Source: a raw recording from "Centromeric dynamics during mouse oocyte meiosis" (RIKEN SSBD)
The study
The collection holds confocal time-lapses of mouse oocytes in meiosis, on SUMO, PIAS ligases, Sgo2 and PP2A at centromeres, and on centromeric cohesion. Four recordings with the same description of PP2A-B56-mNeonGreen are listed; this is the one with 8 missing frames. Nobody chose it for what it shows, so it may be uneventful.

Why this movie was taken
To follow a PP2A-B56 fusion in a living oocyte together with the chromosomes. Green is PP2A-B56-mNeonGreen; magenta is H2B-mCherry, marking chromosomes. No drug, mutation or other treatment is stated, and the stage at the first frame is not recorded. Single panel, 30 µm field, 0.068 µm per pixel; 234 frames about 4.3 min apart, 0 to 1002 min. Each frame is a maximum projection of 10 planes 2.7 µm apart, so depth is lost and objects at different heights can overlap. Images are smoothed, gamma 0.8, with one fixed contrast per channel for this movie, so a weak channel can show mostly background. Bleaching is uncorrected. The missing frames are black, and jumps of the whole field are probably the microscope re-centring on the chromosomes.

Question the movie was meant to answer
Where is the PP2A-B56 signal relative to the chromosomes, and do its location and brightness change over the recording as the chromosomes change shape or position?

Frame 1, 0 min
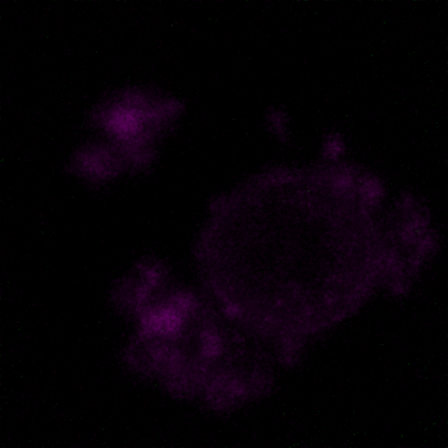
This is a mouse oocyte, a cell that waits in prophase I with its chromosomes inside a large nucleus, the germinal vesicle. When meiosis resumes, the envelope breaks down, the bivalents condense and a spindle aligns them. Separase then cuts arm cohesin so that homologues part, while cohesin at the centromeres must survive to hold sister chromatids together until meiosis II. In other work, Sgo2 recruits PP2A-B56 to centromeres, where it keeps the cohesin subunit Rec8 dephosphorylated and resistant to cleavage; B56 also helps to stabilise kinetochore-microtubule attachments. The movie asks where and when the tagged phosphatase gathers on the chromosomes.

The oocyte appears still to be in prophase arrest. H2B-mCherry shows diffuse, uncondensed chromatin, with no separate bivalents. Some of it forms a shell around a dark sphere about 12 µm wide, most likely the nucleolus, as in the "surrounded nucleolus" state of fully grown oocytes; other clumps lie apart, probably elsewhere in the nucleus. No envelope is labelled, so its integrity is inferred. PP2A-B56-mNeonGreen shows no signal above scattered background, either on chromatin or around it. The fusion may be scarce, not yet made in quantity, or too dispersed to register at this contrast, so this does not prove absence.

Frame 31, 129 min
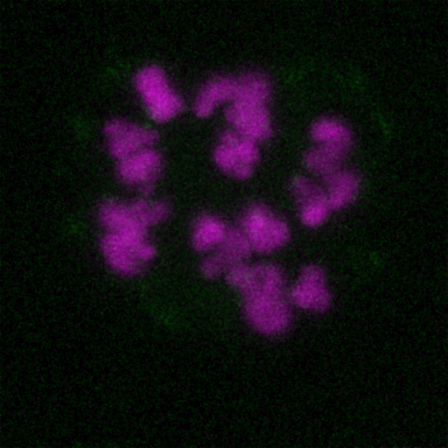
The oocyte has resumed meiosis. For about the first 40 minutes the nucleus persisted, supporting the prophase reading. At 43 min PP2A-B56 filled a sharply bounded disc about 24 µm wide, outlining the germinal vesicle, so the fusion is present but had been below display or kept out before. In a sister recording with a brighter display the fusion starts in the cytoplasm, excluded from the nucleus, and floods in just before the chromatin collapses. The same entry through a failing envelope is likely here; the organelle-poor nucleus could then outshine the cytoplasm.

The disc shrinks and dims at 47 to 52 min, and by 56 min the nuclear pool has dispersed, only a remnant of the nucleolus is left and the chromatin has drawn into a compact cluster, placing breakdown between 43 and about 56 min. The chromosomes then separate into stubby bodies, probably condensed bivalents, and spread over about 17 µm. Microtubules assembling among them probably push them outward, as known in early prometaphase.

From about 80 min PP2A-B56 builds up as a rounded haze that encloses the chromosomes, about 21 µm across and twice as bright as the cytoplasm outside by 129 min, with small patches at its rim. Its place and shape fit the early ball of spindle microtubules, with patches perhaps at microtubule-organising centres, although exclusion of organelles from the spindle region could also produce it. The chromosomes carry no distinct centromeric foci, so recruitment there is low or below detection.

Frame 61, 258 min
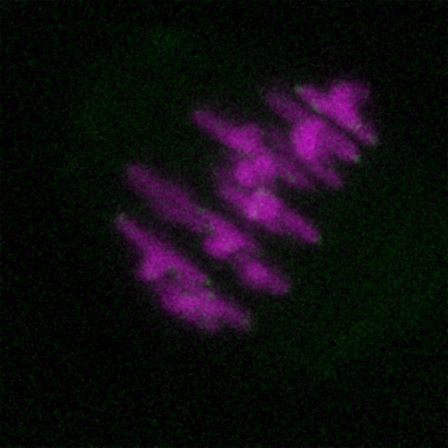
The oocyte is building a bipolar spindle and pulling its bivalents into biorientation. The scattered, stubby bivalents started to stretch one by one around 172 to 194 min, and by 237 min most lay parallel as rods, many about 6 to 8 µm long. Kinetochores of paired homologues are probably being drawn toward opposite poles while chiasmata, held by arm cohesin, resist. The PP2A-B56 haze around them changes from a ball about 21 µm across to a barrel about 28 by 19 µm by 237 to 258 min, its long axis parallel to the rods. That is the form a spindle takes as it becomes bipolar, so the haze probably marks the spindle region. Barrel and bivalents then turn together by roughly 30° by 258 min, so the spindle rotated as a unit, with or without the oocyte. The rods are still staggered, so alignment is incomplete, and no homologues have clearly separated.

PP2A-B56 forms faint foci on the chromosomes from about 172 to 189 min, as stretching begins, and by 237 min they sit at many pole-facing tips on both sides. Mouse chromosomes are telocentric, so these tips are where the centromeres should lie. This fits recruitment by Sgo2, though BubR1 at kinetochores can also bind B56. The surrounding haze dims slightly while the foci gain contrast, so a rising amount of fusion protein does not explain them, although stretching also exposes the tips.

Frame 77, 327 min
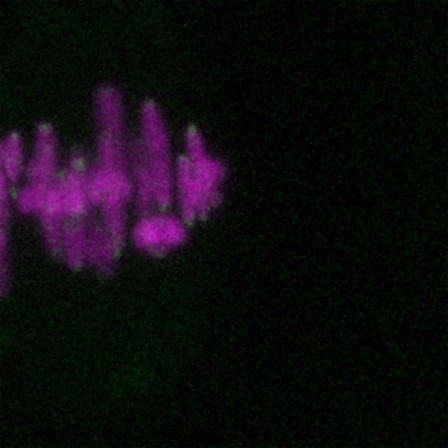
The oocyte is still in prometaphase I, bringing its bivalents closer to a shared plate without yet parting homologues. The rods turned together by roughly 40°, mostly before 305 min, and the PP2A-B56 haze that outlines the spindle region turned with them, so the spindle, or the whole oocyte, rotated as a unit. At 292 to 305 min bivalents were still staggered along the axis; by 314 to 327 min most share a dense central band of H2B, with thinner ends drawn toward both poles. Chiasmata probably still resist kinetochore pulling there. Compact, unstretched bivalents lie poleward of the band at 314 and 327 min, perhaps the same one, probably re-orienting or lacking balanced tension, although an end-on view could look similar. Part of the plate has now left the field.

PP2A-B56 foci mark more tips, on both pole-facing sides, strengthening their assignment to centromeres. Between 258 and 327 min the foci gain about 40% in contrast, and the signal along chromosome bodies rises by about 70% above the surroundings. H2B and the spindle haze stay level, so this looks like real recruitment and not just better-exposed tips. In other work, Sgo2 and PP2A likewise build up at mouse oocyte centromeres through prometaphase I (PMC12436617). This placement suits both cohesin protection and attachment stabilisation, so location alone cannot separate these roles.

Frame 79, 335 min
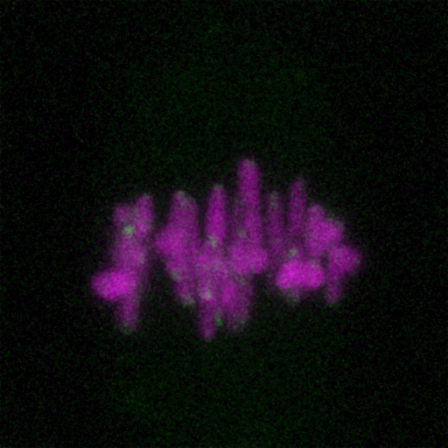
The oocyte is still in prometaphase I, adjusting bivalents along the spindle axis without parting homologues. One long bivalent, its poleward tip about 9 µm from the H2B band at 331 min, lies only about 6 µm away at 335 min. Its tip had been closer at 327 min, so this looks like an excursion and return, probably from changing kinetochore pulling or polar ejection forces; tilt could contribute. The whole plate, about 18 µm wide, is visible again after the field shift.

The compact bivalent beside it persists and now lies nearer the plate, with PP2A-B56 foci on both pole-facing sides. My earlier suggestion that it lacked balanced tension is therefore weakened: it may be bioriented, with a chiasma near the centromeres and arms splayed sideways, unless an overlapping neighbour supplies one focus.

PP2A-B56 shows no clear overall gain. Foci remain at many tips, while those within the array probably mark centromeres of bivalents overlapping in projection.

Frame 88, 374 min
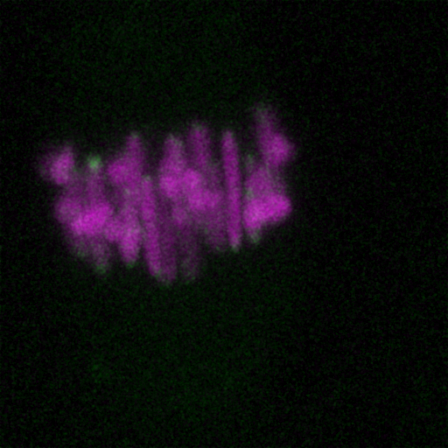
The oocyte stays in late prometaphase I, reshuffling bivalents around the plate while holding homologues together. At 361 min a stretched bivalent, or an overlapping group, reached about 3 µm poleward of its neighbours, on the side opposite the earlier excursion; by 370 min nothing protruded as far. Such swings are probably imbalances between kinetochore pulling and polar ejection forces, although changing overlap in projection could contribute. The array keeps its overall dimensions, about 17 µm wide and 12 µm along the spindle axis, so alignment has not clearly tightened since 335 min.

At 374 min one bivalent stands clear as a thin, continuous rod about 8 µm long, with faint PP2A-B56 at its ends. Its unbroken H2B fits homologues under tension, still joined by chiasmata. PP2A-B56 remains in small foci at pole-facing tips on both sides. These brighten and fade between frames without a clear trend, probably partly with depth and overlap, but the signal along chromosome bodies keeps rising, by roughly a quarter since 335 min with H2B level. PP2A-B56 is therefore gathering on arms as well as centromeres, probably through other chromatin-bound partners; in human cells, Cdk1 favours its binding to the chromosomal scaffold RepoMan (PMC4703885). Arm cohesin evidently still holds, and there is no sign of anaphase.

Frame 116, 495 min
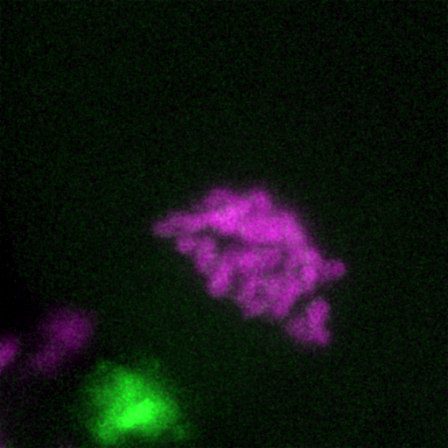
The oocyte has completed homologue separation and is finishing polar body extrusion. Up to 434 min the bivalents still formed one array, with PP2A-B56 at pole-facing tips on both sides. By 439 min two H2B groups lay about 14 µm apart, and by 456 min about 20 µm, so separase cut arm cohesin and homologues parted within about four minutes. A dark cleft indents the cytoplasm on both sides between them from 447 min, leaving one group in the polar body.

PP2A-B56 climbs on the chromosome bodies until about 430 min. At 439 min it first appears as faint patches midway between the separating groups, then as a beaded line about 15 µm wide at 443 min, which shortens to about 13 µm at 447 min and a bright curved bar of 7 to 8 µm at 456 min. This is its strongest signal so far. It fits the central spindle drawn together by the furrow; in other cells PP2A-B56 acts with KIF4A there (PMC7108865). The bar becomes a rounder mass, probably the midbody, by 469 to 495 min.

Chromosomal PP2A-B56 falls by roughly 40% at anaphase onset. A few poleward spots persist to about 447 min and then mostly fade, but a weak, even signal stays on the chromosomes, so the loss is partial.

The retained chromosomes draw together, are most compact at 482 to 490 min, and loosen into a tangle at 495 min, with no clear nucleus. They are probably reorganising for meiosis II.

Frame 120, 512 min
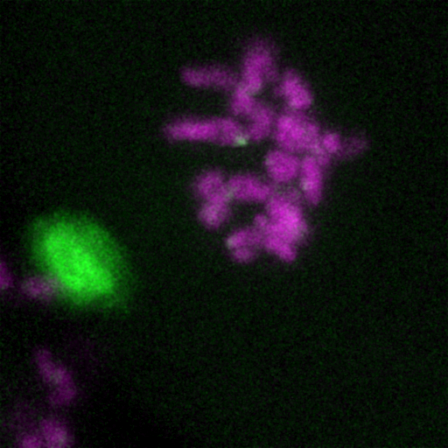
The oocyte is entering meiosis II without rebuilding a nucleus, and its retained chromosomes are resolving into separate bodies. The tangled H2B mass loosens at 499 min, projects rods by 503 min and shows clear gaps by 512 min, broadening across its short side from roughly 8 to 13 µm. Cyclin B-CDK1 is probably rising again, while a new spindle pushes the chromosomes apart; some rotation could exaggerate the spread.

PP2A-B56 never left the chromosomes entirely, but now it condenses into foci again. One appears within the even signal at 499 min, several by 503 to 507 min, and the clearest sits at the inner end of a rod about 5.5 µm long at 507 to 512 min. This suits a telocentric centromere with its arm pointing outward, so the fading of foci at anaphase was temporary. Sgo2 probably recruits it again, though most chromosomes still lack clear foci. The polar body chromosomes also separate, with possible faint foci.

The probable midbody keeps its strong PP2A-B56 and rounds into a smooth oval about 7 µm long, so this pool persists rather than supplying the centromeres wholesale.

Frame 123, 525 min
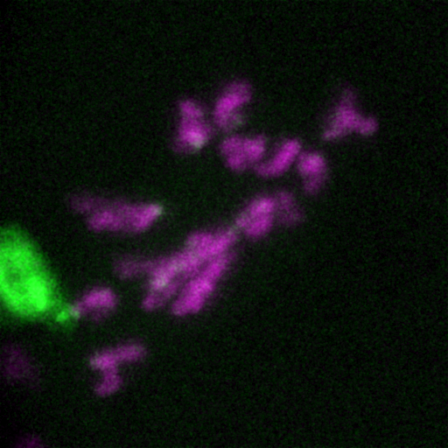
The oocyte is in prometaphase II, and its chromosomes are being dispersed as separate pairs of sister chromatids. The retained set spreads from about 15 to 26 µm along its long axis in 13 minutes, and gaps open between many chromosomes. A growing spindle probably drives this, through microtubule pushing on the arms and kinetochore-driven movements, though rotation into the image plane could add to it.

The isolated rod now resolves into two roughly parallel strands whose outer ends diverge, with PP2A-B56 at their shared inner tip. Other chromosomes are V-, L- or Y-shaped. This is what dyads should look like after arm cohesin is cut but centromeric cohesin survives, so the focus sits where protection is needed, although the movie does not test that role. Foci sharpen between 507 and 516 min to about the contrast they had in late meiosis I, and roughly ten are visible across the set, so centromeric recruitment is recovering on more than the one isolated dyad.

The probable midbody keeps strong PP2A-B56 and tapers toward one dyad. A small spot there may be that dyad's centromere overlapping in projection, so transfer between them cannot be inferred.

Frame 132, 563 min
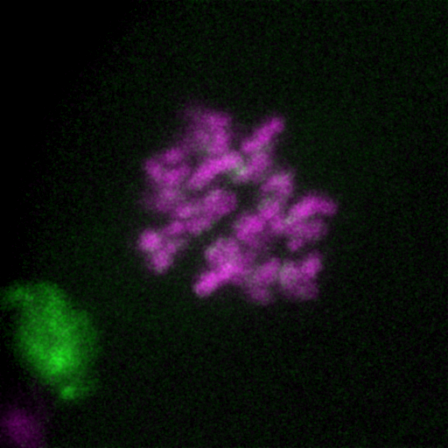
The oocyte is gathering its scattered dyads into one array, as expected when a meiosis II spindle takes control of them. Up to 542 min they form a broad arc of separate groups, with one dyad stranded several µm away. By 550 min no dyad is clearly isolated, and by 563 min the retained set is about 15 by 14 µm, down from about 25 µm long. Kinetochore capture and motors probably draw them inward, though a turning spindle could shorten the projection. Many rods are roughly parallel, but no narrow plate has formed, so this remains prometaphase II or a tilted view of alignment.

PP2A-B56 foci mark several dyads at 538 to 542 min, some at tips, then stand out less as chromosomes overlap. The signal over the chromosomes as a whole rises, by roughly 40% relative to H2B since 516 min, while the cytoplasm stays level, so PP2A-B56 is loading along the chromosomes again, as it did in meiosis I. The probable midbody dims progressively, perhaps by disassembly or a change in depth; bleaching alone is unlikely, because the chromosomal signal rises meanwhile. It keeps its tapered end after the adjacent dyad has moved away, so that small spot probably belonged at least partly to the midbody.

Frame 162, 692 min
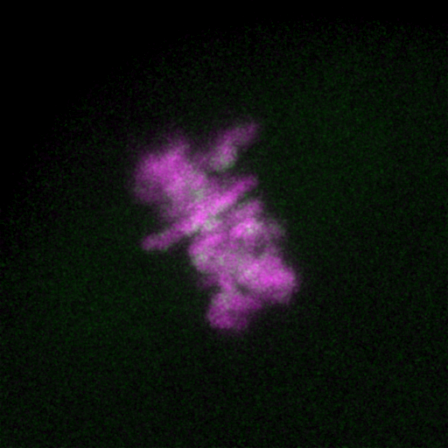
The oocyte has brought its dyads onto a metaphase II plate and appears to hold them there. They were still loosely grouped at 585 min, but by 606 min the array had narrowed to about 7 µm at its middle, with rods lying across the plate, along the presumed spindle axis. Bipolar kinetochore pulling probably did this, although a turn to edge-on view could contribute. The plate then keeps flared, untidy ends and turns gradually by about 30°, without sister separation. Known CSF arrest, in which Emi2 restrains APC/C, would explain this stability.

PP2A-B56 now covers whole chromosomes but is enriched at midplate, where it is nearly twice as strong relative to H2B as at the poleward ends; one outlying rod carries it at its inner end at 692 min. Meiosis I showed pole-facing foci; here sisters probably meet at midplate centromeres, with arms splayed poleward. Relative to H2B the total rises by about 40% from 568 to 692 min, which overlap alone would not produce because it brightens both signals. PP2A-B56 therefore keeps accumulating on the plate.

The probable midbody has faded sharply by 606 min while still in view, then disappears, through disassembly or a change in depth.

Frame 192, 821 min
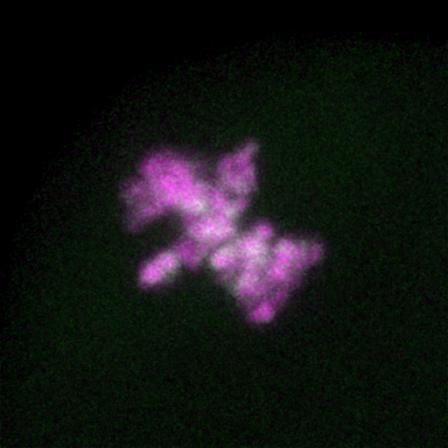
The oocyte keeps its chromosomes on the metaphase II plate for another two hours, so the proposed CSF arrest still fits, but the plate loses some order. The plate stays about 13 to 15 µm long, turns by roughly 20° and never parts into two sister sets. After 757 min gaps open within it, and short H2B bodies stand off on both sides: toward one pole at 765 and 787 to 796 min, toward the other at 770 min and repeatedly afterwards. At 821 min one about 3.5 µm long lies about 4 µm from the midplane, with fainter H2B between it and the plate, so it may be a dyad arm, a misaligned dyad or a prematurely separated chromatid. Many chromosomes now look shorter and thicker than the slender rods at 692 to 714 min, perhaps through continued condensin-driven compaction, although tilt also foreshortens them.

PP2A-B56 is still strongest at midplate, supporting centromeres there, but it keeps rising relative to H2B, by about 20% since 692 min, and the poleward ends catch up: at 821 min they carry over 80% of the midplate ratio, against little more than half before. The outlier carries it too. Spread along the arms explains this better than overlap, which should brighten both signals.

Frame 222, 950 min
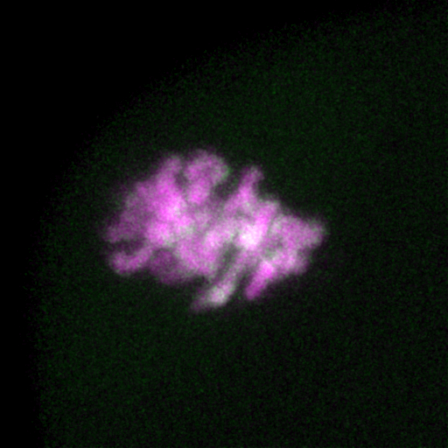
The oocyte still holds its chromosomes in metaphase II without separating sisters, but individual chromosomes make excursions from the plate. The outlier seen at 821 min is gone by 843 min, when a body projects toward the opposite pole; nothing stands off at 864 min. Another leaves by 886 min, reaches outward as a rod with a thin H2B link at 907 min, extends about 8 µm at 929 min, and lies much closer in at 950 min. Unbalanced kinetochore pulling or unstable attachment probably drives this, but identities cannot be followed across these gaps, and overlapping dyads could mimic one long rod.

PP2A-B56 covers the plate, with one compact focus in its broader half at about 899 to 916 min. The outlying rod carries a clear patch in its poleward part at 907 min, stronger relative to H2B than the plate itself, and is again bright near its tip at 950 min. This suggests a displaced centromere trailing its arm; a separated chromatid remains possible. The chromosomal signal continues to creep up, by about 10% relative to H2B since 821 min, so loading is slowing but has not been lost.

The plate broadens to about 15 by 11 µm by 950 min, through tilt or loosening. Slender rods are visible again, weakening my suggestion of progressive compaction; foreshortening is likelier.

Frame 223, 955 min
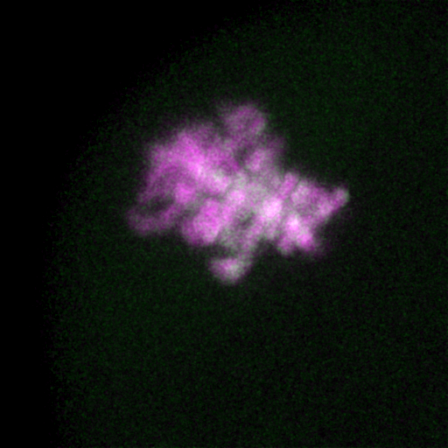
The oocyte still holds its dyads in metaphase II, with no separation into two sister sets. Over about four minutes only single chromosomes at the plate's edges reposition, as the plate keeps its length of about 15 µm and most of its pattern.

The outlying rod now ends in a compact, sideways-turned body still joined to the plate by fainter H2B, at about the same distance as before. It has probably swung or tilted as kinetochore pulling and microtubule pushing on its arm shifted. On the opposite side a rounded body now stands about 1 to 2 µm farther out than its neighbours, perhaps another loosely held dyad, although tilt or a change in overlap could also expose it.

PP2A-B56 remains over the plate, strongest at midplate, and on the outlying body, beside its strongest H2B, without clear gain or loss over these minutes. Whatever moves the outlier has not stripped it of the phosphatase. Because PP2A-B56 now covers whole chromosomes, its presence there does not by itself mark a centromere, nor does it distinguish a dyad from a separated chromatid.

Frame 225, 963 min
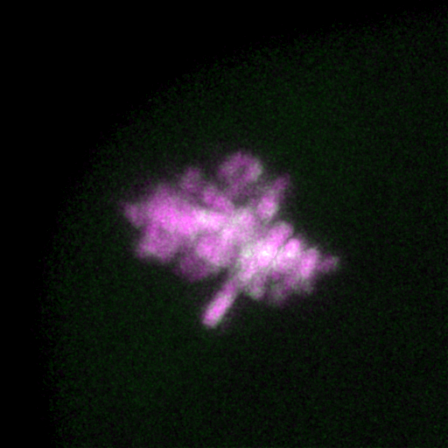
The oocyte still holds metaphase II, and its plate now reads as a tighter band. Over about eight minutes the array turned by roughly 15°, its length stayed near 15 µm, and several dyads at one end now lie as parallel rods along the presumed spindle axis. Such a quick change suggests that the spindle rolled more edge-on, so the broadening at 950 min was probably at least partly tilt.

The sideways-turned outlier has probably straightened into a slender rod, about 3 to 4 µm of it outside the plate and continuous with H2B inside. The rounded body on the opposite side remains, now with a looped outline that could be curved dyad arms.

PP2A-B56 is brightest at midplate, partly because chromosomes overlap there. It follows the rod roughly in proportion to its H2B, without a distinct poleward focus. This weakens my suggestion of a displaced centromere: the rod may be an arm extending from a midplate centromere, though its inner end is hidden by overlap. Sisters show no general separation.

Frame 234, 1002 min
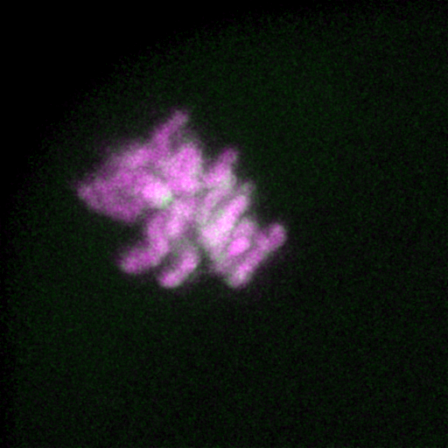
The oocyte ends the recording still in metaphase II, with dyads shifting around the plate and no separation into two sister sets. The long rod extending from one side at 963 min is gone by 972 min, when only a shorter body remains there, and that body lies against the plate by 976 min. Kinetochore forces probably drew it in, or its arm tilted out of view, so its excursion was reversible. Another body, standing off the opposite side from 972 to 980 min, rejoins the mass by 989 min. By 1002 min gaps separate many parallel rods, and a new slender one projects poleward. One half of the array is about 10 µm broad, so the tighter band at 963 min was not lasting.

PP2A-B56 still covers the chromosomes and is strongest at midplate, at the highest level relative to H2B of the recording. One distinct focus, seen on and off from 980 min, sits at the inner edge of a bright H2B body, where a dyad's centromere should lie; it may be the one seen in the same half at about 899 to 916 min. It probably becomes resolved as neighbours move apart. PP2A-B56 therefore persists during the proposed CSF arrest, but persistence is not proof of protection: in other work, centromeric cohesin in metaphase II oocytes was cut once separase was freed, although Sgo2 and PP2A were present (PMC12436617).

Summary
The oocyte resumed meiosis, divided once and was still in metaphase II at the end. It began in prophase; PP2A-B56 filled the nucleus at 43 min, and the envelope had broken down by about 56 min. A haze of the fusion then enclosed the chromosomes, first as a ball and from about 237 min as a barrel, probably marking the spindle region. Condensed bivalents scattered, stretched from about 172 min and gathered around a plate by 314 to 327 min. Kinetochore pulling against chiasmata probably created this stretch. Homologues separated between 434 and 439 min, as expected when separase cuts arm cohesin, and one set entered the polar body. Without visibly rebuilding a nucleus, the retained chromosomes resolved into dyads, dispersed by 525 min, then formed a plate by 606 min. Individual chromosomes moved in and out, but sisters did not separate generally through 1002 min, consistent with CSF arrest. In other work, Sgo2-recruited PP2A-B56 protects centromeric Rec8 in meiosis I, and B56 also stabilises attachments. The localisation here suits both roles, but the movie tests neither.

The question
The movie largely answers it. PP2A-B56 is undetectable at 0 min, fills the nucleus at 43 min, and forms chromosomal foci from about 172 to 189 min, at pole-facing bivalent tips by 237 min. The foci gain contrast until about 327 min. The signal on whole chromosomes keeps rising, about sevenfold above its surroundings from 138 to 430 min while H2B and the surrounding haze stay nearly level. At anaphase it falls by roughly 40% and foci fade, as a strong band forms between the sets from 443 min. Foci return from 499 min, with one at a dyad's inner tip at 507 to 525 min. In metaphase II PP2A-B56 covers the chromosomes, strongest at midplate, and rises relative to H2B from about 0.26 at 568 min to 0.52 at 980 min in display units. Two sister recordings repeat this rise, fall and rise. Both location and brightness therefore change. Absolute amounts remain uncertain because the display is clipped and non-linear, projection hides depth, expression is uncontrolled, and no centromere marker confirms the sites.

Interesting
1. PP2A-B56 spreads over whole chromosomes in each metaphase and partly leaves at anaphase I. The rise is clear and is not H2B bleed-through; its cause is uncertain. Cdk1-dependent binding to RepoMan, known in human cells (PMC4703885), would fit, but overexpression filling weaker sites could too. Endogenous tagging, a B56 mutant that cannot bind such partners, and Cdk1 inhibition would separate these.

2. The strongest PP2A-B56 signal starts as a line about 15 µm wide between the sets at 443 min, shortens to 7 to 8 µm by 456 min as the furrow closes, and has faded sharply by 606 min. A central spindle becoming a midbody is likely, and the pool might support late cytokinesis. Tubulin and KIF4A co-imaging and a B56 mutant unable to bind KIF4A would test this.

3. Chromosomes leave the metaphase II plate while PP2A-B56 persists there and on the outliers (from about 765 min). Attachments may be unstable despite the phosphatase, or some bodies may be separated chromatids. The excursions are fairly clear, though tilt contributes; their cause is uncertain. Faster, deeper imaging with centromere and tubulin markers, alongside untagged controls, would help.

